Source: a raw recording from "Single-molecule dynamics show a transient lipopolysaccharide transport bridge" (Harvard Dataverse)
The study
The authors image bacteria (inferred to be live Escherichia coli) carrying one dye-labelled subunit, LptA, B, C, D or E, of the machine that carries LPS from the inner to the outer membrane. Some recordings are fast, for tracking; others are slower, for measuring how long spots last.

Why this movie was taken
It is one of several lifetime recordings of LptA, the periplasmic subunit, in untreated cells, collected so that many spots can be measured. Grey is labelled LptA (tag and exact dye unknown), seen by TIRF, which lights only the cell side next to the coverslip. Single panel; cell outlines are not shown; no stimulus. These are the first 150 of 400 frames, 0.50 s apart (0 to 74.8 s). A spot-rich 30.7 µm square was cropped and enlarged to 0.080 µm per pixel, lightly smoothed, with a static background subtracted and fixed contrast; the brightest objects saturate. No bleach or drift correction. Spots are diffraction-limited and can also vanish by bleaching, blinking or leaving the lit zone; some may be dye on the glass. Brightness and spot counts are not comparable between movies.

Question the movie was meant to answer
How long do individual LptA spots stay visible in untreated cells?

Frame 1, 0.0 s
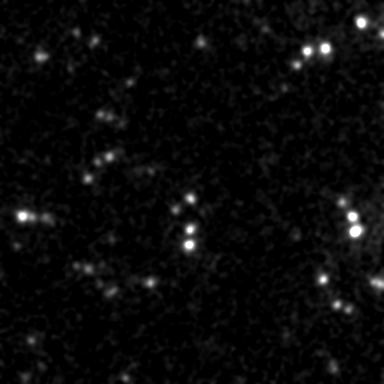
LptA is the periplasmic part of the machine that carries LPS to the cell surface. In work on E. coli, the ATPase LptB, with LptF and LptG, extracts LPS from the inner membrane and passes it to LptC. One or more LptA molecules then link LptC to LptD, which with LptE inserts LPS into the outer leaflet of the outer membrane; how many LptA make one bridge is not known [PMC8727689]. Each ATP cycle is thought to push a file of LPS along this protein bridge. The open question is whether the bridge is a lasting structure or one that repeatedly assembles and falls apart. An LptA molecule free in the periplasm should diffuse fast enough to blur away, so a sharp spot probably marks LptA held in place, most likely in a bridge.

At the start, the cells already hold about forty such spots. Many lie in short rows of two to four, about 1–1.5 µm apart and spanning 2–3 µm, as expected for sites spread along single rods or neighbouring cells. Their brightness varies widely, so some sites may hold several labelled LptA or sit closer to the glass. One frame cannot separate bound LptA from dye on the glass, nor give any lifetime.

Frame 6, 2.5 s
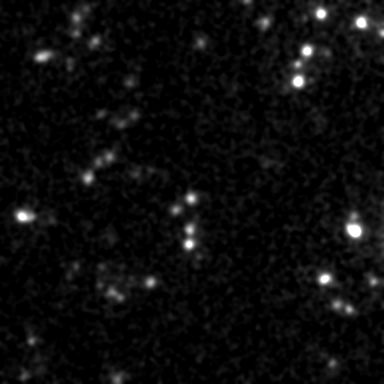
LptA is already showing a wide spread of lifetimes: some molecules stay held for the whole 2.5 s, while others appear or vanish within one or two frames. The four central spots and several neighbours stay put, as expected for LptA anchored in bridges, although dye on the glass would look the same.

In the cluster near the upper right edge, one bright spot dims at 1.5 s, is bright again about 0.3 µm away at 2.0 s, and is nearly gone by 2.5 s, while its closest neighbour barely changes. The return may therefore be a second LptA. About 3 µm away, a new spot is faint at 2.0 s and bright at 2.5 s, and another has appeared above the cluster. These probably report LptA newly captured by bridges, or one molecule released and caught again, but dye blinking on is possible.

In the right-hand row, the faintest member is lost by 0.5 s and the middle one has dimmed by 2.5 s. Release and bleaching cannot yet be told apart.

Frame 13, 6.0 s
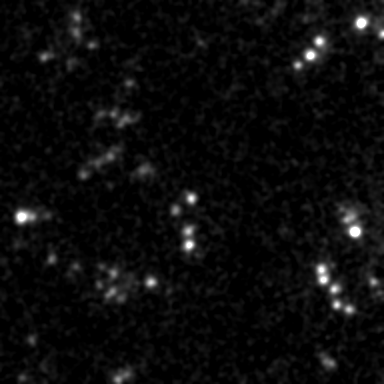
LptA sites are turning over one at a time within the same cells, as expected if bridges form and come apart independently. In the upper right cluster, the brightest LptA spot holds through 5.0 s, is dim at 5.5 s and gone by 6.0 s, while a fainter neighbour 1.4 µm away stays. Neither focus drift nor a cell lifting off explains so local a loss; release or bleaching could, and the dim frame may be a loss partway through the exposure or one of several dyes going first.

Just above, the spot stretches at 4.0 s and then settles about 0.5 µm away, so either LptA shifted or a second LptA was captured as the first left. Another LptA appears beside it at 3.5 s and stays.

The lower right row gains a lasting site by 4.0 s and another at 6.0 s. Because the new spots extend an existing line, LptA captured in cells seems likelier than dye landing on glass. The four central spots have now lasted 6 s.

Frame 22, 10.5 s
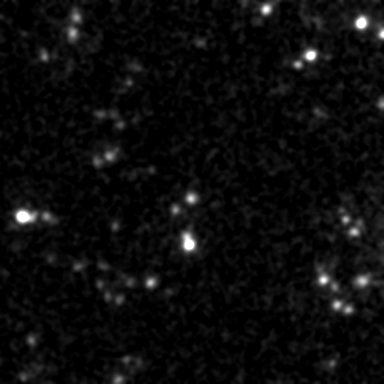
LptA now shows both extremes side by side: some molecules stay held for about a second, others for the whole record so far. In the lower right row, five sites hold through 8.0 s; the middle one then fades by 9.0 s and the uppermost is lost by 10.0 s, while a neighbour only 0.8 µm from it persists. That supports independent turnover.

Just above, the brightest LptA site at least halves at 6.5 s, in the same half-second that a bright spot appears about 2.7 µm away. The new spot is gone by 8.0 s, and the first site stays at its dimmer level to 10.5 s. One of several labelled LptA may have been released, caught further along the cell and lost again, although two unrelated events would look the same.

The upper right row gains a fourth site at 8.0 s that vanishes by 10.0 s; its former end member is already lost to a smear at 8.5 s.

The central group persists, but its lower pair draws together, from about 1.2 µm apart at the start to 0.7 µm, so a bound LptA shifted or another was captured between them. Bleaching could still explain the losses.

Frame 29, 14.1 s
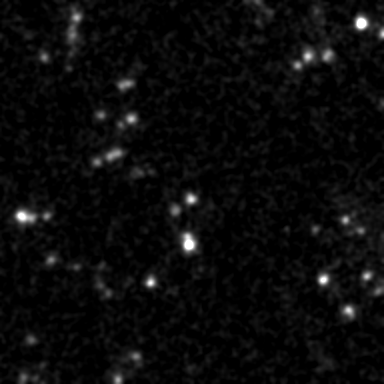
LptA is being lost and regained close to, but not exactly at, the same positions, so bridge sites that outlast the LptA molecules passing through them are possible but not shown. In the upper right row, one LptA is held about 1.2 µm from the brightest member at 11.0–11.5 s and is gone by 12.0 s; the brightest disappears by 12.6 s. At 14.1 s LptA is held again 0.25–0.35 µm from both old positions, while their dim neighbour stays throughout, so a focus change is unlikely. That offset is about ten times the wander of LptA held elsewhere, so capture at neighbouring sites, or movement of one molecule, fits better than refilling of one fixed site. Permanent bleaching cannot explain the returns by itself, but dye blinking could contribute.

Near the right edge, another LptA brightens at 10.5 s, is bright at 11.0–12.6 s and is lost by 13.1 s, a stay of 2–2.5 s. In the lower right, a site disappears by 11.0 s and one is filled about 0.5 µm away by 12.0 s, while the upper left group gains an LptA from 11.0 s that stays. The four central spots have now lasted 14 s.

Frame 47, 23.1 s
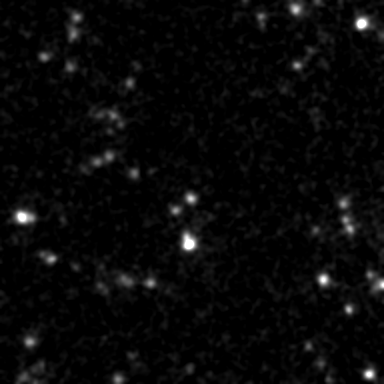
LptA in the upper right cell alternates between loosely confined and sharply held states, which weakens the idea of fixed sites being refilled. By 15.6 s the two returned spots have given way to a blurred patch, probably LptA moving during the exposure. A very bright, sharp spot then holds from 16.6 to 19.1 s; it falls to about half at 19.6 s, only a patch remains at 20.1 s, and that fades by 23.1 s. Its weak neighbour about 2.4 µm away holds throughout. Loss spread over two frames fits several LptA leaving in quick succession, or one bright cluster moving off or losing contact with the glass; saturation would hide smaller steps.

Along the lower edge, LptA is captured at 16.6 s, held at even brightness to 20.1 s and gone by 21.1 s, a stay of about 4 s seen from start to end; another appears about 2.6 µm away at 22.6 s and stays.

The four central spots have now lasted 23 s. If they carry single dyes, bleaching is slow enough that many losses after 1–4 s are probably release, though blinking remains possible. If they are multi-dye sites or stuck on the glass, that argument fails.

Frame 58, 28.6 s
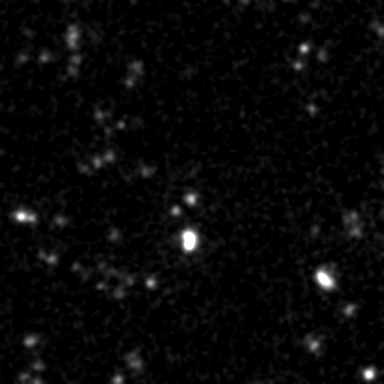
Labelled LptA builds up at some sites while it is lost from others, so the sites are not simply bleaching away. In the lower right, a long-held LptA spot keeps its brightness to 26.6 s, brightens by 27.6 s and is elongated at 28.6 s, as expected if a second LptA is captured less than a micrometre away. The upper member of the lower central pair also brightens, while the upper pair and the corner spot barely change, which argues against refocusing. Two nearby bridges, a mobile LptA or a dye blinking on all remain possible.

Near the upper right edge, bright LptA that had been held since the start disappears within one frame after 25.1 s, so it stayed at least 25 s. About 3.4 µm away, another is absent at 24.6 s, held at 25.1–26.6 s and gone by 27.6 s. Both are present at 25.1 s, so one molecule did not simply move across.

The central sites have lasted 28.6 s, but the brightening weakens my use of them as single-dye bleaching controls.

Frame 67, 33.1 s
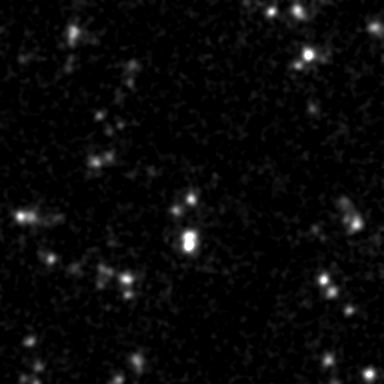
Labelled LptA gathers and then largely disappears within seconds in what is probably one cell near the right edge. The signal there is faint at 28.6 s, a sharp spot by 29.1 s, very bright at 31.1 s and split into a short line at 32.1 s. By 33.1 s only one weaker spot and a curved haze remain. Several LptA captured and released nearly together would fit, but that is not the independent turnover I proposed earlier. A mobile cluster, or that part of the cell moving against the glass, would also explain it; the steady central sites, now at 33 s, rule out general refocusing.

In the lower right, the stretched LptA spot resolves by 29.6 s into two about 1.2 µm apart, too far to share one bridge. The second is missing as a separate spot at 30.6–32.1 s and back by 32.6 s, through recapture, blinking or movement.

To the left of the central group, LptA held at even brightness since the start is lost in a single step at 30.1 s while neighbouring spots stay, as expected for one molecule released, or one dye bleached, after at least 29.6 s. At the top right, one LptA holds from 30.1 s while its neighbour leaves and one reappears nearby.

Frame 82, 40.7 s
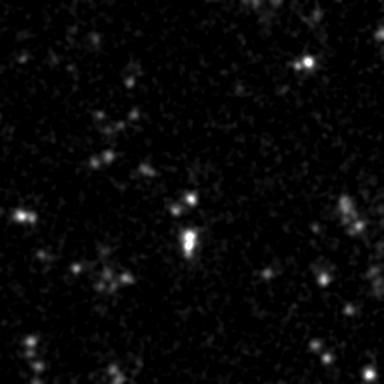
LptA repeatedly concentrates and disperses within the same stretch of what are probably single cells, while other LptA stays held throughout. In the cell near the right edge, two sites about 2 µm apart at 34.1 s give way to one very bright spot at 35.6 s and only haze by 37.1 s, echoing the 31 s episode; a weak spot is back at 40.7 s. This recurrence favours a mobile LptA cluster or repeated contact with the glass over many bridges filling and emptying by chance.

In the lower right row, LptA flanks a lasting site about 1.0 and 1.2 µm away on its two sides at 33.6–34.1 s, but neither flanker remains by 35.1 s. Another lies beside it at 37.1 s, the site brightens at 38.2 s, then dims by 40.7 s. Brief added capture fits; so does a mobile LptA passing through or dye blinking.

In the upper right, bright LptA is missing at 35.1–35.6 s and a replacement holds about 0.6 µm away from 36.6 s, too far to be the same bridge unless the site moved. The central sites have lasted 40.7 s.

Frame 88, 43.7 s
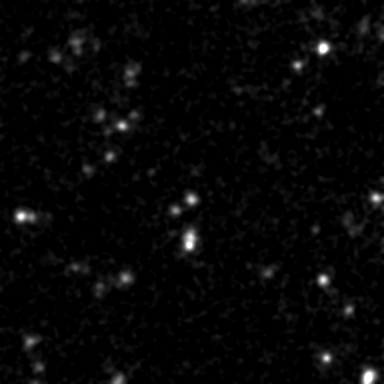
LptA in the upper right cell, or neighbouring cells, leaves one site as bright LptA appears at another, while nearby LptA stays held. The brighter member of the close pair dims at 41.7-42.2 s, is bright again at 42.7 s and is nearly gone by 43.2 s, when a very bright spot appears about 1.7 µm away and stays to 43.7 s. Its partner remains throughout. Bleaching cannot explain the recovery, but blinking or loss and recapture could. A freed periplasmic LptA could probably cross 1.7 µm within half a second, so release and recapture is possible; the new spot's brightness fits several dyes or closer contact with the glass at least as well.

Other LptA newly held by 41.2-41.7 s, one about 4 µm from this pair and one at the right edge, is still there at 43.7 s. The upper left group also gains a lasting bright site at 41.2 s. In the lower right, one LptA is lost by 41.2 s while its neighbour 1.4 µm away stays, again a local loss. The central sites have lasted 43.7 s.

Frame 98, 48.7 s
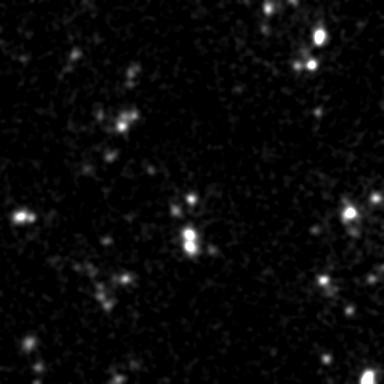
LptA in the cell near the right edge gathers again, this time gradually: a faint haze at 43.7 s becomes a broad patch, then a sharp spot by 47.7 s and a very bright one at 48.7 s. This is the third such episode. The move from patch to spot over a few seconds fits a mobile LptA cluster slowing down, or that part of the cell settling against the glass, better than chance capture by separate bridges. LptA about 2 µm away stays steady.

In the upper right, the bright LptA site dims and shifts about 0.8 µm by 45.2 s, then holds its new place. From 47.7 s a second LptA is held about 0.6 µm from it, so the very bright, elongated signal at 48.7 s is two neighbouring sites filled together rather than one site gaining brightness. The old partner persists, and LptA is held sharply beside it, 1.1 µm away, from 47.7 s. Another LptA at the top lasts from 46.2 s.

In the lower right, one LptA stays only about a second near 44.7 s, while its neighbour holds. The central sites reach 48.7 s, but the upper of the lower pair brightens, so they remain poor single-dye bleaching controls.

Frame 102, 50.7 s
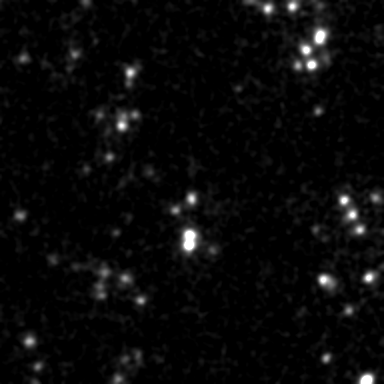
LptA in the cell near the right edge redistributes rather than simply dispersing. Within half a second, the one very bright site gives way to three along a straight line about 2.7 µm long, roughly a rod's length. The middle one is dimmer than before but almost in place; the lower is still faint and blurred at 49.7 s, and all three are sharp by 50.2-50.7 s. Several labelled LptA leaving a crowded site and being caught along the envelope would fit; so would the cell settling flatter on the glass and bringing weakly lit sites into view. My single mobile cluster cannot explain this episode unless it broke up.

At the left edge, two neighbouring LptA sites about 1 µm apart fade together over about 1.5 s, leaving one weak spot. Shared loss suggests local lift-off or movement more than independent release.

Elsewhere, LptA newly held at the top and brighter in the upper left persists from 49.7-50.2 s to 50.7 s. The central sites remain, ruling out general refocusing.

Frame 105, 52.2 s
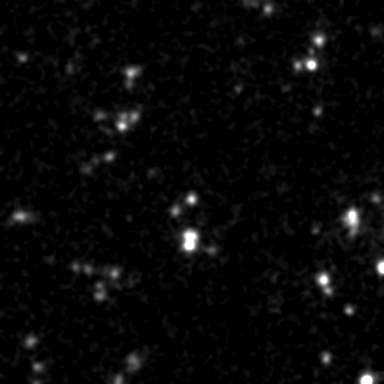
LptA in the cell near the right edge lets go of the ends of its three-site row almost as quickly as it spread. The lower site falls to haze by 51.2 s while the other two stay sharp; the upper is only a dim patch at 51.7 s, and by 52.2 s the middle site has brightened into a short streak. Loss of opposite ends at different times, with the middle kept, weakens my suggestion of a cell settling flat and fits short-lived capture, perhaps with recapture near the middle. Local rocking or a mobile cluster remains possible.

Just below, bright LptA smears at 51.2 s and is gone by 51.7 s, as another appears about 1.2 µm away and becomes very bright: probably movement or recapture. In the lower right, a weaker LptA shifts about 0.6 µm beside a stationary one, so probably only one is firmly held.

In the upper right, one LptA is lost by 52.2 s while the close pair below stays unchanged, so the loss is local. The central sites reach 52.2 s.

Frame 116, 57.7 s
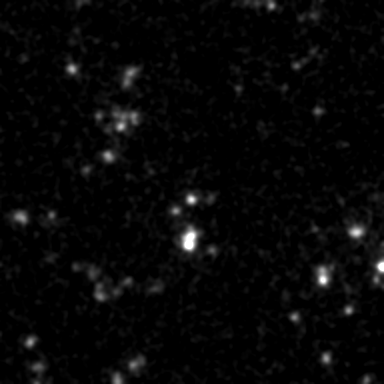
LptA in the cell near the right edge shifts again from one holding site to another. The streak resolves at 53.2 s into two sites about 0.9 µm apart, and one remains at 54.2 s. It is dim by 55.2 s, then LptA concentrates 1.2–1.4 µm from the first site, very bright at 56.7 s and weaker at 57.7 s. The dim gap fits release, diffusion and recapture, or a mobile cluster; rocking on the glass also remains possible.

In the lower right, LptA held about 2.5 µm from a lasting site at 53.2–53.7 s is nearly gone by 54.2 s. The lasting site is then very bright and elongated until 56.7 s, and resolves into two about 0.8 µm apart at 57.2 s, so the brightening probably came from LptA held at two nearby sites.

In the upper right, one LptA is lost by 53.7 s and another by 56.7 s, while the weak partner stays, again one at a time. The bright corner site, occupied since 22.6 s, falls away within about 1 s and is almost gone by 54.7 s, suggesting several dyes or local lift-off; the central sites last to 57.7 s.

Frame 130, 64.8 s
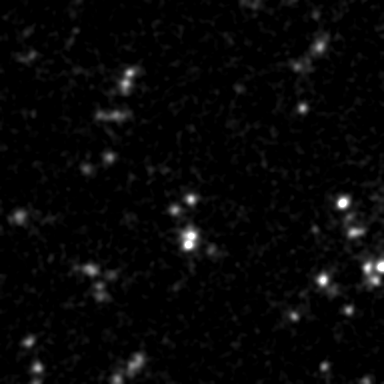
LptA in the cell near the right edge again switches between sharply held and blurred at one place. The spot holds to 60.2 s; a second, very bright one about 1.8 µm away is there only at 59.7 s and is haze half a second later. The first spreads into a weak patch at 61.2–61.7 s, is sharp and bright at 62.2 and 63.3 s, and dim between and after. From 64.3 s LptA is held about 2.5 µm away and is very bright by 64.8 s, while a dim streak remains. Release and recapture, a mobile cluster or local contact with the glass still fit, but bleaching does not explain the recovery.

In the lower right, the site's companion is gone by 59.7 s, just as the site becomes very bright; it returns to a lower level by 61.2 s. The companion may have been recaptured there briefly, or the site's dye fluctuated. Two weaker neighbours hold throughout, so focus did not change.

Two longer stays end here. In the upper right, LptA held since about 41 s is lost by 58.2 s, and another is captured about 1.2 µm from its place at 60.7 s. In the upper left, the off-axis LptA captured at 41.2 s fades over about a second and is gone by 60.7 s, after some 19 s, leaving a straight row nearly 3 µm long, as expected for sites along a rod. The central sites reach 64.8 s.

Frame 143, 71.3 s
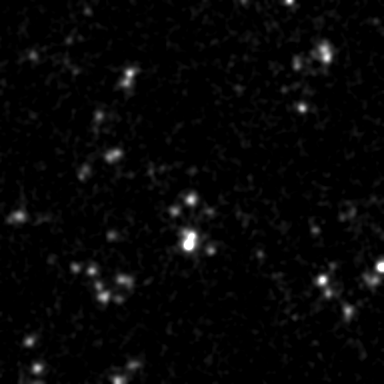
LptA in the cell near the right edge goes from tightly held to spread along the envelope. The very bright site holds to 65.8 s; at 66.3 s both it and its weaker neighbour are only faint haze, and at 66.8 s the neighbour alone is back. Signal is patchy by 68.3 s, forms a thin oval about 3 µm long at 69.3 s, and is only faint haze by 71.3 s. The oval is rod-sized, so it probably traces LptA moving through one cell's periplasm. That favours release inside a cell over dye on the glass, though a cell lifting off could add to the fading.

In the upper right, very bright LptA at 65.8–66.3 s is lost by 66.8 s, and a dimmer pair is back within about 0.4 µm at 71.3 s. LptA about 5 µm away keeps its brightness, which rules out refocusing, but the nearest weak neighbour also falls to about half between 66.8 and 70.8 s, so local lifting could have dimmed both.

In the lower right, LptA is held again about 1.2 µm from the lasting site by 69.8 s. That is the side and spacing seen at 30–34 s but about 0.3 µm from the earlier position, so refilling of the same place is not shown. The central sites last to 71.3 s, and LptA newly held beside the upper pair stays from 65.8 s.

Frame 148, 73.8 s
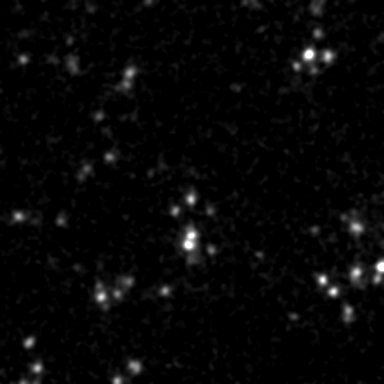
LptA in the upper right cell, or adjoining cells, again lets go of one place and concentrates at another. Its bright paired sites weaken to haze by 72.3 s; a sharp site forms about 1.4 µm from the old one by 73.3 s and is very bright at 73.8 s, with another held 1.5 µm away. A weak neighbour persists through the gap. Release and recapture, or a mobile cluster, fits better than bleaching, but local contact with the glass or blinking remains possible. About 4 µm below, LptA held at even brightness since 60.7 s dims and blurs at 72.8 s, lies about 0.8 µm away at 73.3 s and is gone by 73.8 s. That 12 s stay is seen from start to end, and the shift before the loss looks more like release than bleaching.

In the lower right, LptA beside the lasting site moves about 0.4 µm at 71.8 s and then holds within 0.2 µm of the place occupied at 33–34 s, by movement or by exchange for another LptA.

In the cell near the right edge, the haze left by the oval gathers into a brighter spot by 73.8 s, so LptA was not permanently lost. Just below, one LptA appears for a single frame at 71.8 s, while another, 0.8 µm away, is held from 73.3 s.

The central sites reach 73.8 s, outlasting all this turnover; their full lifetimes remain unmeasured.

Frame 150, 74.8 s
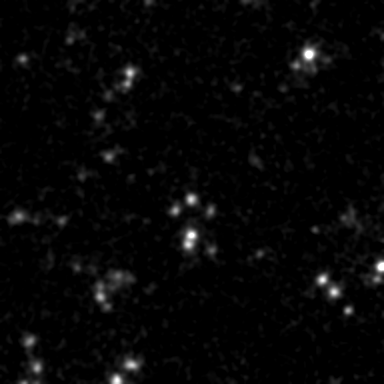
LptA turns over fast at some sites and not at all at others right to the end of this record. In the upper right, the very bright LptA site holds from 73.8 to 74.8 s, while neighbours about 1.5 and 1.9 µm away, both sharp at 74.3 s, are nearly gone half a second later. Their shared loss fits local cell movement at least as well as independent release.

In the cell near the right edge, the regathered LptA spreads to haze by 74.3 s. Just below, LptA held from 73.3 s is lost by 74.3 s, a stay of about a second. In the lower right row, LptA blurs between two held sites at 74.3 s and clears by 74.8 s, probably diffusing along the envelope. A spot far from the other sites is sharp only at 74.3 s; it may be dye touching the glass.

The central sites span all 74.8 s, so visible lifetimes run from half a second to longer than this record. If bridges cause the short stays, many are transient, but bleaching, blinking and stuck dye must be measured before these become binding times.

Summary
LptA forms the periplasmic part of the LPS bridge. In other work, LptB with LptF and LptG drives LPS through LptC and LptA to LptD and LptE in the outer membrane. Free LptA should blur away, so sharp spots probably mark held LptA, although this movie cannot confirm that they are bridges.

Some LptA turned over within seconds while other LptA stayed put. Single sites near lasting neighbours were lost at 6.0, 10.0 and 25.6 s, which excludes general refocusing, and LptA returned near or at lost places at 14.1 and 42.7 s, which permanent bleaching alone cannot explain. Over the whole record, the short-lived spots together fill rod shapes about 2–4 µm long, so most of this turnover happens in cells rather than on bare glass. I first read it as independent bridge turnover. Repeated gathering and dispersal near the right edge (31–33, 34–37, 48–52 and 65–71 s) complicated that view: mobile clusters or cells moving against the glass fit some episodes better. A rod-sized oval at 69.3 s supports LptA moving inside a cell. The central sites lasted all 74.8 s.

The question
The movie answers this partly. LptA spots stay visible from a single frame (71.8 s) to more than 74.8 s, and most stays are short. Of the sharp spots that newly appear, about half last one frame, about a fifth more than 2 s, a tenth more than 5 s and a twentieth more than 10 s; two other untreated LptA recordings give much the same spread. Flickering haze adds to the single-frame class, so these are rough figures, not a mean.

Some stays are seen from start to end: 2–2.5 s near the right edge (lost by 13.1 s), about 4 s at the lower edge (16.6–20.1 s), 12 s (60.7–72.3 s), about 17 s (to 58 s) and about 19 s (41.2–60 s). Others, present from the start, ended after at least 25 and 29.6 s. The central sites, two lower right sites, the left-edge site and the weak upper right neighbour are visible at both ends, so they have only a lower limit; the upper right one dims markedly late on.

Visible time is not binding time, because bleaching, blinking, movement, exchange at one site and stuck dye are not separated. Total signal falls by roughly 40%, so bleaching may shorten stays of tens of seconds. It is less likely to set the 1–4 s stays, if the steady sites carry single dyes; one site of similar brightness vanished in a single step at 30.1 s.

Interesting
1. LptA in the right-edge cell repeatedly alternates between a bright spot, a row and haze. It may be released and recaptured along the envelope, or travel as a cluster. The stretch of envelope it occupies shifts sideways by only about 0.3 µm, so the cell is not sliding, but rocking toward and away from the glass is not excluded. I am confident of the recurrence, not the cause. An envelope marker imaged alongside, in firmly immobilised cells, would expose rocking.

2. LptA reappears 1.1–1.3 µm from the lasting lower right site at 29.6–30.1, 32.6–34.6 and 69.8–74.8 s. The positions at 33–34 and 72–75 s agree within about 0.2 µm; the others are 0.2–0.4 µm off. In other work outer-membrane proteins do not diffuse and LptD lies in clusters [PMC11912417], so LptD clusters could be lasting docking places that LptA revisits. My confidence is low, since a few returns could be chance or blinking. Two-colour LptA–LptD imaging, compared with randomised positions, would test this.

3. The lower central pair lies about 1.2 µm apart at 0.0 s, 0.7 µm at 10–25 s and about 0.85 µm at the end, while the upper pair stays fixed within about 0.02 µm. Cell growth should not bring sites together, so held LptA may shift or be replaced nearby. My confidence is moderate for the change and low for the cause; the upper pair could also be dye on the glass. Faster tracking with sparse labelling, plus fixed cells, would separate these.

